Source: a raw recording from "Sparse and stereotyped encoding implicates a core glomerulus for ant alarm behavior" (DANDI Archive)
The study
The authors image odour-evoked calcium responses in the antennal lobe, the brain's first smell centre, of living clonal raider ants (Ooceraea biroi), using alarm pheromones, general odorants and a paraffin oil control. They ask how alarm pheromones are represented across glomeruli and how alike this is between individuals.

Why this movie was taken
It is one of many recordings, from the unilateral alarm pheromone set (subject ant4-m4-d20-y2022), and was not chosen for what it shows. A worker aged 91-98 days expresses GCaMP6s in olfactory sensory neurons (ObirOrco-QF2, 15xQUAS-GCaMP6s; also ie1-DsRed). The pheromone 4-methyl-3-heptanone (12%) is given from 2.3 to 7.3 s. Right antennal lobe; up is lateral, right is anterior, though the picture may be rotated or mirrored. Left panel: fluorescence, dim planes brightened, fixed contrast. Right panel: largest dF/F among planes over the first two volumes, black 0% or less, white +169%; falls are not shown, and movement or depth drift can cause speckle, patches or bright edges. Maximum projection of 8 of 33 planes, 15 µm apart (35-140 µm deep), so depth is lost and activity between planes may be missed. Sideways shifts corrected per plane; bleaching is not. 40 volumes, about 1.2 s apart, 0-47.18 s; 0.385 µm per pixel.

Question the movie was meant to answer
Does fluorescence in the antennal lobe change around the odour pulse, and if so where, when and for how long?

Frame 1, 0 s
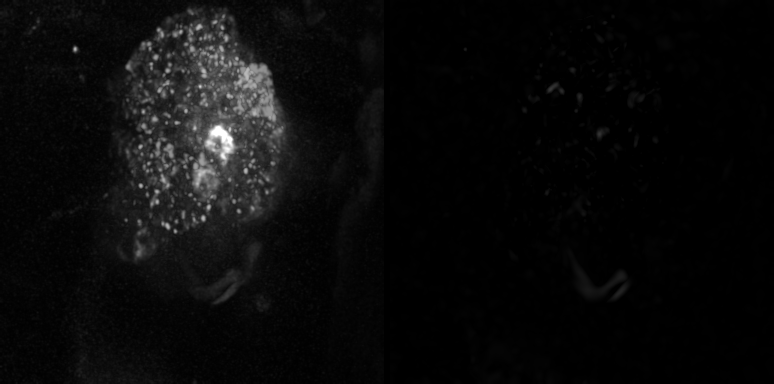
The antennal lobe is the ant's first smell centre, where axons of olfactory sensory neurons enter from the antenna and sort by receptor into glomeruli, about 500 of them in this species. There they normally synapse onto projection neurons, which carry the signal to higher brain centres, and onto local neurons. GCaMP6s is driven from Orco here, so the signal should report calcium in the sensory axons and their terminals, not in their downstream partners. Odour binding to receptor-Orco channels depolarises these neurons, spikes reach the terminals and calcium enters. The experiment asks which glomeruli 4-methyl-3-heptanone, an alarm pheromone, recruits.

The pulse has not begun, so the lobe is at rest. Resting fluorescence outlines an oval neuropil filled with small puncta, perhaps axonal varicosities or, in a worker this old, autofluorescent granules. A very bright, glomerulus-sized ring near the centre, a dimmer one beside it and a densely labelled patch at the lobe's edge could reflect more axons, more indicator or higher resting calcium; brightness alone cannot separate these. The dF/F map is nearly empty, as expected inside its own baseline. Its faint specks, and the curved band beyond the lobe's medial end, probably reflect slight movement rather than odour-driven activity.

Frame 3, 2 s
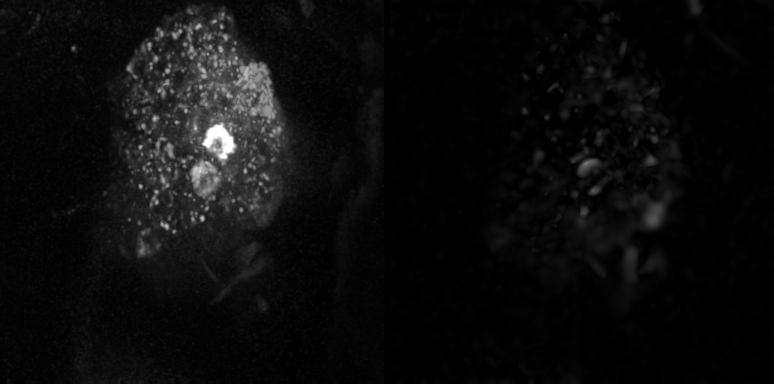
The brain has probably shifted slightly in depth just as the pulse begins, so the first changes cannot yet be read as sensory axons answering the pheromone. This volume falls at about valve opening, leaving little time for odour to reach the antenna, spikes to reach the terminals and GCaMP6s to rise.

The dimmer central glomerulus now shows a fuller, rounder outline, but its dF/F gain is a crescent on one side and a streak on the other, as expected if a different slice of it came into focus. Many puncta fade or change together, and the band beyond the medial end, which was already changing shape before the pulse, changes again. Calcium entry into one glomerulus should instead fill its terminal field. The diffuse patch at the lobe's medial edge and the weak haze nearby are less edge-like, so an early response remains possible; persistence through the pulse would favour it.

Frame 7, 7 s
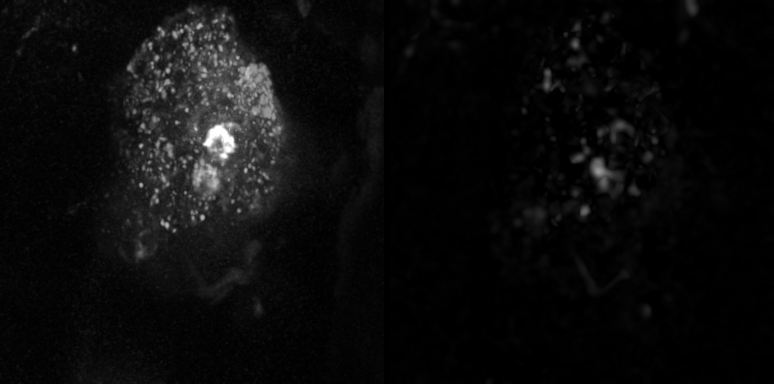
Late in the pulse, sensory terminals in and beside the dimmer central glomerulus probably begin to take up calcium in answer to the pheromone. The gain there weakens at 4 s and is a crescent at 5 s. It then fills in, and by 7 s it is a compact patch on the side facing the ring, averaging nearly 60%, while an arc brightens along the ring's far side from 6 s and reaches slightly beyond its rim. A few neighbouring terminal fields, perhaps in other planes, may be responding together. The delay of several seconds is not suspicious: odour must travel to the antenna, and in other recordings with this preparation responses are usually absent in the first five volumes (PMC11265976). The dimmer glomerulus also changes outline, so a depth shift may shape part of the gain, but by 7 s it is close to its resting form and yet clearly brighter on that side.

The medial-edge patch did persist to 6 s, as I asked of a real response, but it vanished with odour still on, just as the band beyond the lobe changed shape again, so movement explains it better. Most of the lobe shows no sustained gain, which argues against broad recruitment in the sampled planes.

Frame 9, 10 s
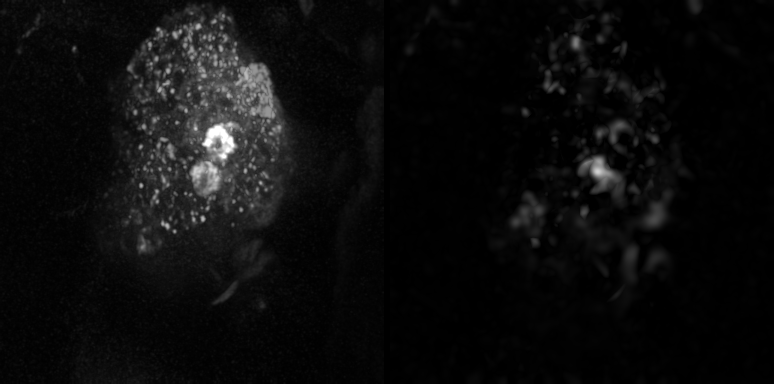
The sensory terminals in the dimmer central glomerulus reach high calcium just after the valve closes at 7.3 s and hold it, so their response probably outlasts the pulse. By 8 s the gain on the ring-facing side averages about 90%, and at 10 s it is about as strong and has spread to the opposite side of the glomerulus, while the arc on the ring's far side persists. Lingering odour, continued firing and slow GCaMP6s decay could all carry the response this far.

The 10 s gain is split into lobes and wedges, and the glomerulus has become rounder and crisper, so the tissue has moved. But this is much the same outline it had from 2 to 6 s, when the ring-facing gain was only about 20 to 40%. A return to that depth cannot by itself double the gain, so calcium is the better explanation for the increase. Softer gains also appear on both sides of the lobe's medial part. The one nearer the bent band returns as that band changes shape, and is probably movement. The opposite one has been building unevenly since 5 s and could be a weak response.

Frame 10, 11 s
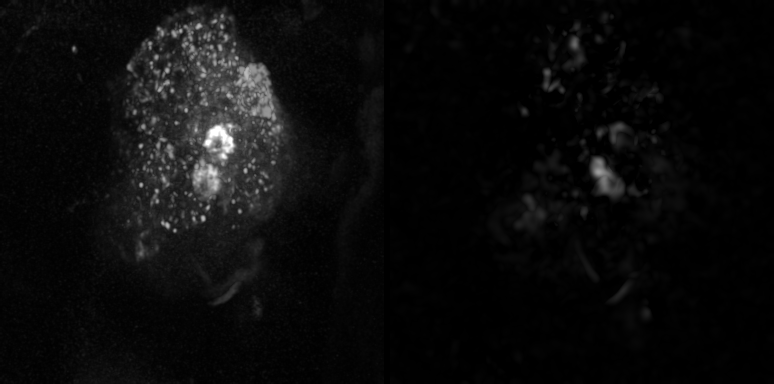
The sensory terminals of the dimmer central glomerulus still hold raised calcium about 4 s after the valve closed, although the tissue has moved again. The glomerulus goes from round and crisp to longer and blurrier, close to its form at rest and at 7 s. In that form its ring-facing side had no gain at 0 s, about 57% at 7 s and about 62% now. This comparison at nearly the same outline favours a response that has not yet decayed. The gain looks weaker than at 10 s and regroups into two lobes, one facing the ring and one along its flank, probably because a different slice is in view rather than because calcium fell in one volume.

The softer patch on one side of the medial lobe nearly vanishes in one volume, while the one opposite fades and spreads. Beyond the lobe, the short streak becomes a longer curved band and its haze goes. Slow GCaMP6s decay would rarely end so abruptly, so movement is the likelier cause of the patch that vanished; the other only fades and remains open. The ring's arc persists, dimmer.

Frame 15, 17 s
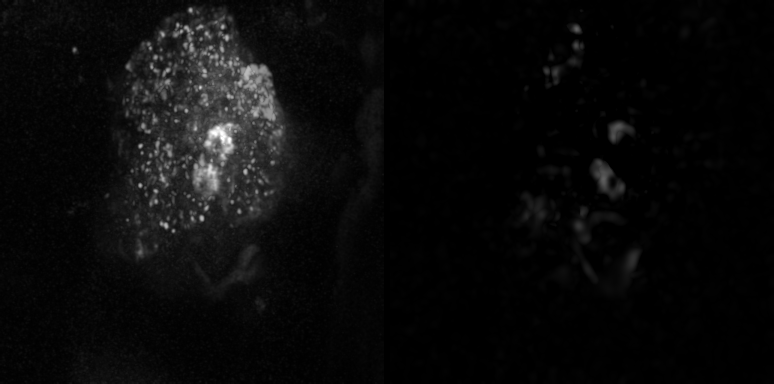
The dimmer central glomerulus starts to lose terminal calcium, slowly, while the brain keeps shifting between depths. At 12 s it becomes rounder and its gain broadens into bright lobes, while the soft patch near the band returns at the lobe's medial edge and the band changes again. By 16 s that patch has gone and the glomerulus is longer and blurrier, much as at 11 s. These joint changes look like tissue returning to an earlier depth, not a second burst of firing: in the rounder form the ring-facing gain at 12 s equals that at 10 s, about 85%.

In the longer form, the same side goes from about 62% at 11 s to 48% at 13 s, and by 17 s it is near 30%, confined to an elongated patch with a dark gap. That fits slow decay from a plateau lasting to about 12 s, though bleaching could contribute.

The ring's arc does not decline; it recovers from 12 s and is still clear 10 s after valve closure. GCaMP6s decay alone would rarely last so long, so its sensory terminals probably see lingering odour or keep firing, with some depth drift possible.

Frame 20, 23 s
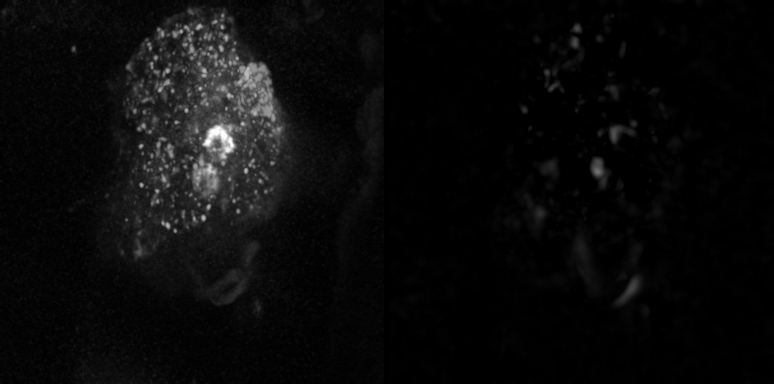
The pheromone response is shrinking: in the dimmer central glomerulus the flank loses its gain steadily, from about 25% at 17 s to 6% at 23 s, leaving a compact patch on the side facing the ring. From 17 to 22 s this glomerulus keeps a fairly steady outline. The ring-facing gain rises and dips between volumes, from about 30 to 46%, roughly half its peak or less. Falling calcium should fade more evenly, so small shifts probably add this wobble on top of a slow decline.

The ring's arc weakens by 23 s but remains almost 16 s after valve closure, too long for GCaMP6s decay alone without lingering odour or continued firing. In a repeat of this odour in the same ant, gain in both places also outlasted the pulse by many seconds, so the long tail is probably a property of the response rather than one chance depth offset. One soft medial-lobe patch comes and goes between volumes, so it is probably not activity. At 23 s the ring sharpens, the band beyond becomes a loop and lateral speckle increases, indicating another tissue shift.

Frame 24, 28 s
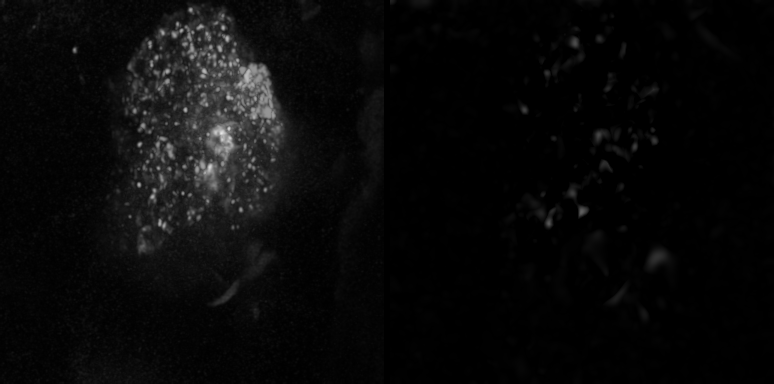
The terminals of the dimmer central glomerulus lose most of their remaining calcium by 27 s, and then the two central glomeruli are most likely carried to another depth in one abrupt step between 27 and 28 s. While its outline changes little, the ring-facing gain falls from about 30% at 24 s to 11% at 27 s, and the ring's arc thins too, so this decay came before the step. Until then the ring keeps its bright, hollow form. By 28 s the ring is a much dimmer, mottled patch, the dimmer glomerulus is a narrow, broken streak, and its last gain has split into small fragments.

Sudden silencing of these sensory neurons could lower terminal calcium, but GCaMP6s usually decays more slowly, and silencing would not redraw both outlines while puncta rearrange, the lobe's medial tip sharpens and the band beyond changes shape.

The step shows how movement changes these glomeruli: they dim and fragment together in one volume. That is unlike the earlier gains, which built over several volumes and outlasted several changes of outline. The step therefore does not undo the case for a response, but it removes only a small residue and cannot date its end. The new medial specks are probably not recruitment.

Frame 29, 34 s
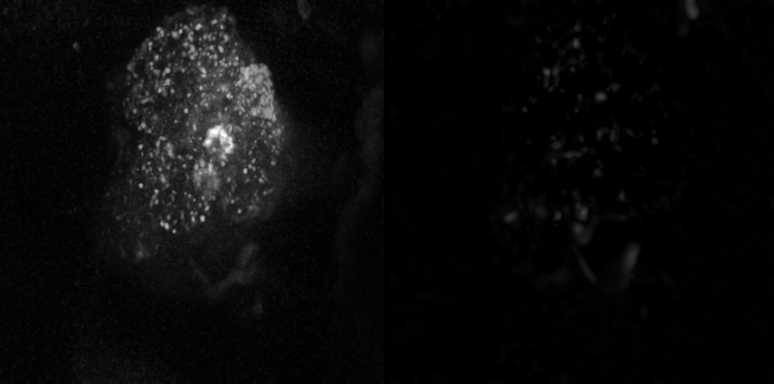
The two central glomeruli return to their earlier form within one volume, supporting displacement rather than silenced sensory neurons for the 28 s step. By 29 s the ring is bright and hollow again and its neighbour is rounded. An abrupt burst of firing could brighten both, but would not restore their outlines.

With the ring back in view, its arc of gain also returns, faintly, at close to its strength before the step, and then wanes to a few per cent by 34 s. Its terminals are thus probably finishing a slow return toward baseline that the displacement only hid for one volume. The dimmer glomerulus likewise regains a small ring-facing wedge at 29 s that wanes by 31 s, then reappears in fragments at 33 s.

Those fragments coincide with medial specks and a band shape resembling 28 s, and both change again at 34 s. The tissue is thus probably moving back and forth, perhaps through muscle or haemolymph pumping. Small gains persist at the medial edge and outside the lateral end, but the latter lies beyond the glomeruli, so neither suggests late recruitment.

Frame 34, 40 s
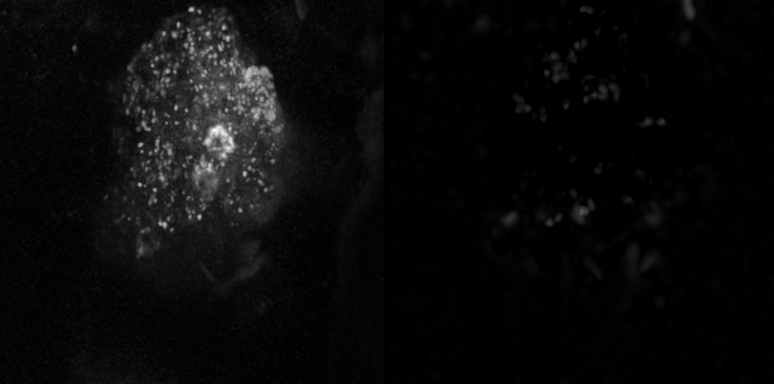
The sensory terminals of the two central glomeruli now look close to resting calcium, more than 25 s after the valve closed, because neither holds a sustained gain through these volumes. At 35 s the tissue again resembles its resting pose, and the ring-facing gain there is nil. The ring does become dimmer and less hollow at 36 to 38 s, then recovers by 40 s, but its outline changes too, so a small depth shift explains this better than a pause in firing. Since the map hides falls, it cannot rule out calcium slightly below baseline.

The soft patch at the lobe's medial edge flares at 35 s, has all but gone by 38 s, flares again at 39 s and fades at 40 s. Both flares coincide with the band beyond the lobe curving into a fuller loop. Spontaneous firing could make a glomerulus flicker, but would not reshape that band. Recurrence this long after the odour strengthens the movement reading of this same patch during and just after the pulse. New lateral specks at 39 and 40 s lie among shifting puncta and probably have the same cause.

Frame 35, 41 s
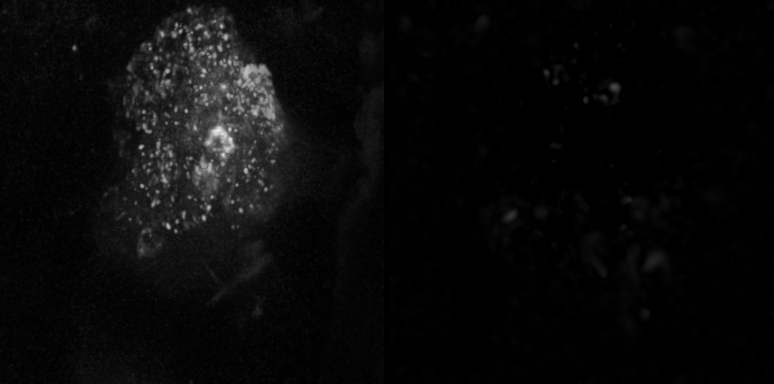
The sensory terminals stay near rest, and the lobe is mostly settling after the latest tissue shift. The lateral specks that appeared at 39 to 40 s thin out, and the brighter cluster near the medial end is gone within one volume. GCaMP6s loaded by real firing usually takes longer to clear, and these losses coincide with the puncta rearranging and the band beyond the lobe changing from a curve to a straighter streak. Displacement therefore explains them better than a brief burst of firing.

One compact spot remains beside the densely labelled patch at the lobe's edge. It is much smaller than the central glomeruli and lies among shifting puncta, so it is probably a punctum moved into focus rather than a glomerulus becoming active.

The ring and its dimmer neighbour keep nearly the same outlines as at 40 s and show no clear gain. With their shape steady, this supports terminal calcium close to baseline, although a small fall would be hidden.

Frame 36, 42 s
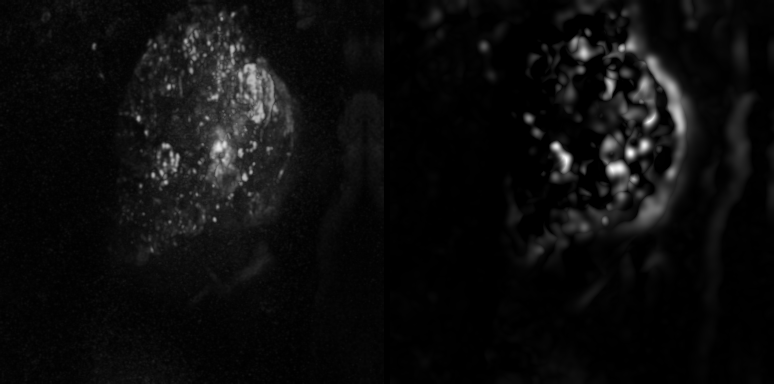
The whole antennal lobe is abruptly displaced and distorted within one volume, the largest movement so far, probably because the ant contracted muscles that pull on the brain or shift haemolymph. The lobe's edge swings outward past the densely labelled patch, leaving a continuous crescent of dF/F gain along that margin, where labelled neuropil now occupies formerly dark space. Tissue well outside the lobe gains a matching faint outline.

A broad volley from the sensory neurons could also brighten many glomeruli, but calcium entry would fill terminal fields in place. Here the gains are fragments interleaved with gaps, the dense patch is drawn into streaks, the ring loses its hollow form and its dimmer neighbour can no longer be separated. A new ring-like cluster of puncta opposite the dense patch probably comes from another depth.

My view at 41 s that the lobe was settling was premature. Terminal calcium cannot be judged from this volume; return of the earlier outlines and loss of these gains together would confirm displacement.

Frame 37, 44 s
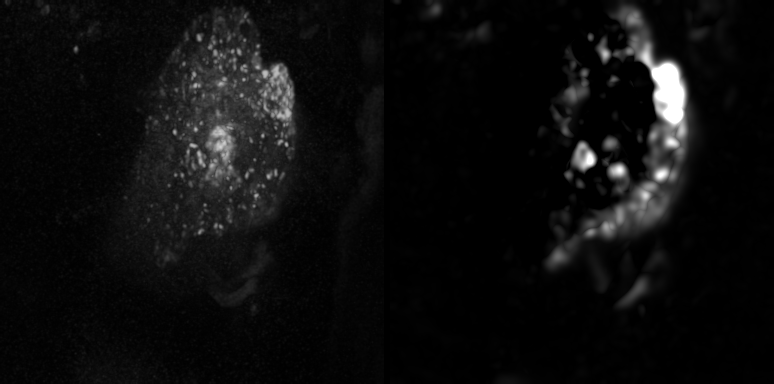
The ant's brain has not sprung back but is displaced further. The lobe now seems to be held in a new pose, probably by sustained muscle contraction or a shift in haemolymph pressure. The densely labelled patch, drawn into streaks at 42 s, is compact and granular again, so the tissue probably moved less while this volume was scanned.

That patch now bulges from the lobe's edge and carries the strongest dF/F gain yet, saturating the map. A late burst from its sensory neurons is unlikely: the patch is not clearly brighter than before, and its gain lies over formerly dark space, with none where the patch used to sit. The marginal crescent widens and fills with puncta as the opposite edge draws inward, which fits the lobe sliding and deforming.

The ring is compact again, but beside a different cluster of puncta. The return I wanted as a test at 42 s has not come, so terminal calcium remains unreadable.

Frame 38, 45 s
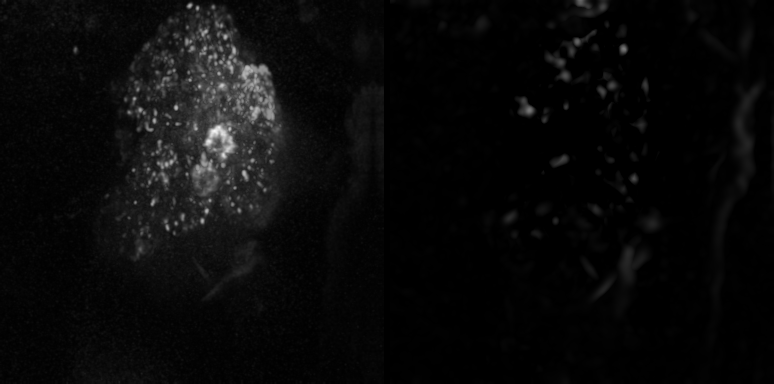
The antennal lobe springs back to its earlier pose within about one volume, so the return test I set at 42 s is now met: displacement, not a burst of sensory firing, made the strong gains at 42 to 44 s. The ring is bright and hollow again with its rounded, dimmer neighbour beside it. The densely labelled patch sits back at its earlier margin, and its saturated gain and the whole crescent vanish together. GCaMP6s loaded by intense firing would usually fade over longer and could not restore these outlines. The pose I called held at 44 s was therefore brief, probably a short muscle contraction that relaxed and let the brain recoil.

Recovery is incomplete: scattered puncta still show small gains, the band beyond the lobe is now straight, crossing streaks, and tissue well outside keeps a faint wavy outline. Neither central glomerulus shows clear gain, so their terminals are again probably near resting calcium, with no sign of a late pheromone response.

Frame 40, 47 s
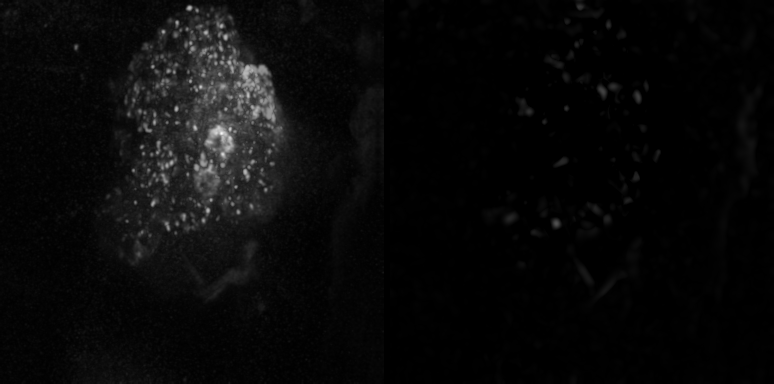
The antennal lobe finishes relaxing after its recoil: a fast return by 45 s, then slower settling over two volumes, as soft tissue often does once a pull is released. The wavy outline well outside the lobe fades in steps, and many lateral puncta lose their small gains. Settling is not complete: the band beyond the lobe flares as a single streak at 46 s, then dims into a V, while the medial tip sharpens into small hollow outlines and one punctum there brightens. A late burst of sensory firing would not reshape that band, so a small depth shift is likelier.

The ring and its dimmer neighbour keep their outlines without clear gain, so their terminals probably end near resting calcium. Over the recording, these two places are the main candidates for a pheromone response: rising from 6 to 7 s, highest around 8 to 12 s and fading over the next 20 s or so. Comparing volumes with matching outlines keeps that rise and fall, and a repeat of this odour in the same ant brightens the same two places with the same onset. A real response is therefore likely, although movement distorts its size and shape and weak or unsampled glomeruli could have been missed.

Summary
Olfactory sensory neurons carry odour signals from the antenna to glomeruli in the antennal lobe, where spikes admit calcium into their terminals and GCaMP6s brightens. At rest (0 s) the lobe shows many puncta, a bright ring-shaped glomerulus and a dimmer neighbour.

During the pulse (2.3 to 7.3 s) most of the lobe shows no sustained gain. From 6 to 7 s the dimmer glomerulus gains fluorescence on its ring-facing side, and an arc brightens along the ring's far side. The neighbour's ring-facing gain is highest, about 85 to 90%, between 8 and 12 s, dips in between as the tissue shifts, and falls to roughly half or less by 17 to 23 s and about 11% by 27 s; the arc fades later.

The brain moves throughout. At 28 s both glomeruli change form for one volume, then return with faint remnants of gain. From about 35 s neither holds a sustained gain. From 42 to 44 s the lobe deforms strongly, then recoils by 45 s and settles by 47 s, probably as muscles contract and relax. Those late, strong gains vanish with the displacement, so they are not sensory firing.

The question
Yes, probably, and in few places. Fluorescence changes around the pulse most convincingly in the dimmer central glomerulus and, more weakly, along the neighbouring ring, with a faint possible response at one side of the medial lobe. The gain starts at 6 to 7 s, is strongest around 8 to 12 s, and decays over about 20 s. Movement cannot explain all of it: in volumes where the tissue closely resembles its resting pose, the ring-facing gain is nil at 0 s, about 57% at 7 s, 62% at 11 s, 48% at 13 s, 36% at 23 s and nil at 35 s. A repeat of the same odour in this ant brightens the same two places from 7 s, and another, steadier ant shows a similar time course. Sparse responses to this pheromone are also expected: workers two months old had a median of two responding glomeruli (PMC11265976). Movement still distorts size and shape, and the 42 to 45 s episode confirms that displacement creates strong false gains. No oil control was compared, so a response to the air pulse itself is not excluded. Weak, unsampled or inhibitory responses remain possible.

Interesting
1. The brain makes abrupt, reversible movements at 28 to 29 s and 42 to 45 s. They could be spontaneous muscle contractions or haemolymph pumping, or a delayed motor reaction to an alarm cue. Other trials in this ant show similar jumps at other times, one as the valve opened, before odour could act, which favours spontaneous movement. I am confident of the displacement but unsure of its cause. Muscle recordings or video of antennae and mouthparts, compared across pheromone and oil trials, would test this.

2. Two adjacent glomeruli stand out at rest, and one is hollow. Sensory terminals may crowd the ring's rim, or these neurons may express more indicator or fire more at rest. The hollow form recurs, in this ant's other trials too, but its cause is uncertain. Antibody staining for synapses and GCaMP, plus recordings after silencing the antenna, would separate these.

3. Bright puncta fill the lobe and shift with the tissue. They may be axonal varicosities, indicator aggregates or age-related autofluorescent granules; I cannot tell which. Comparing emission spectra in young and old workers, with and without GCaMP, would help.

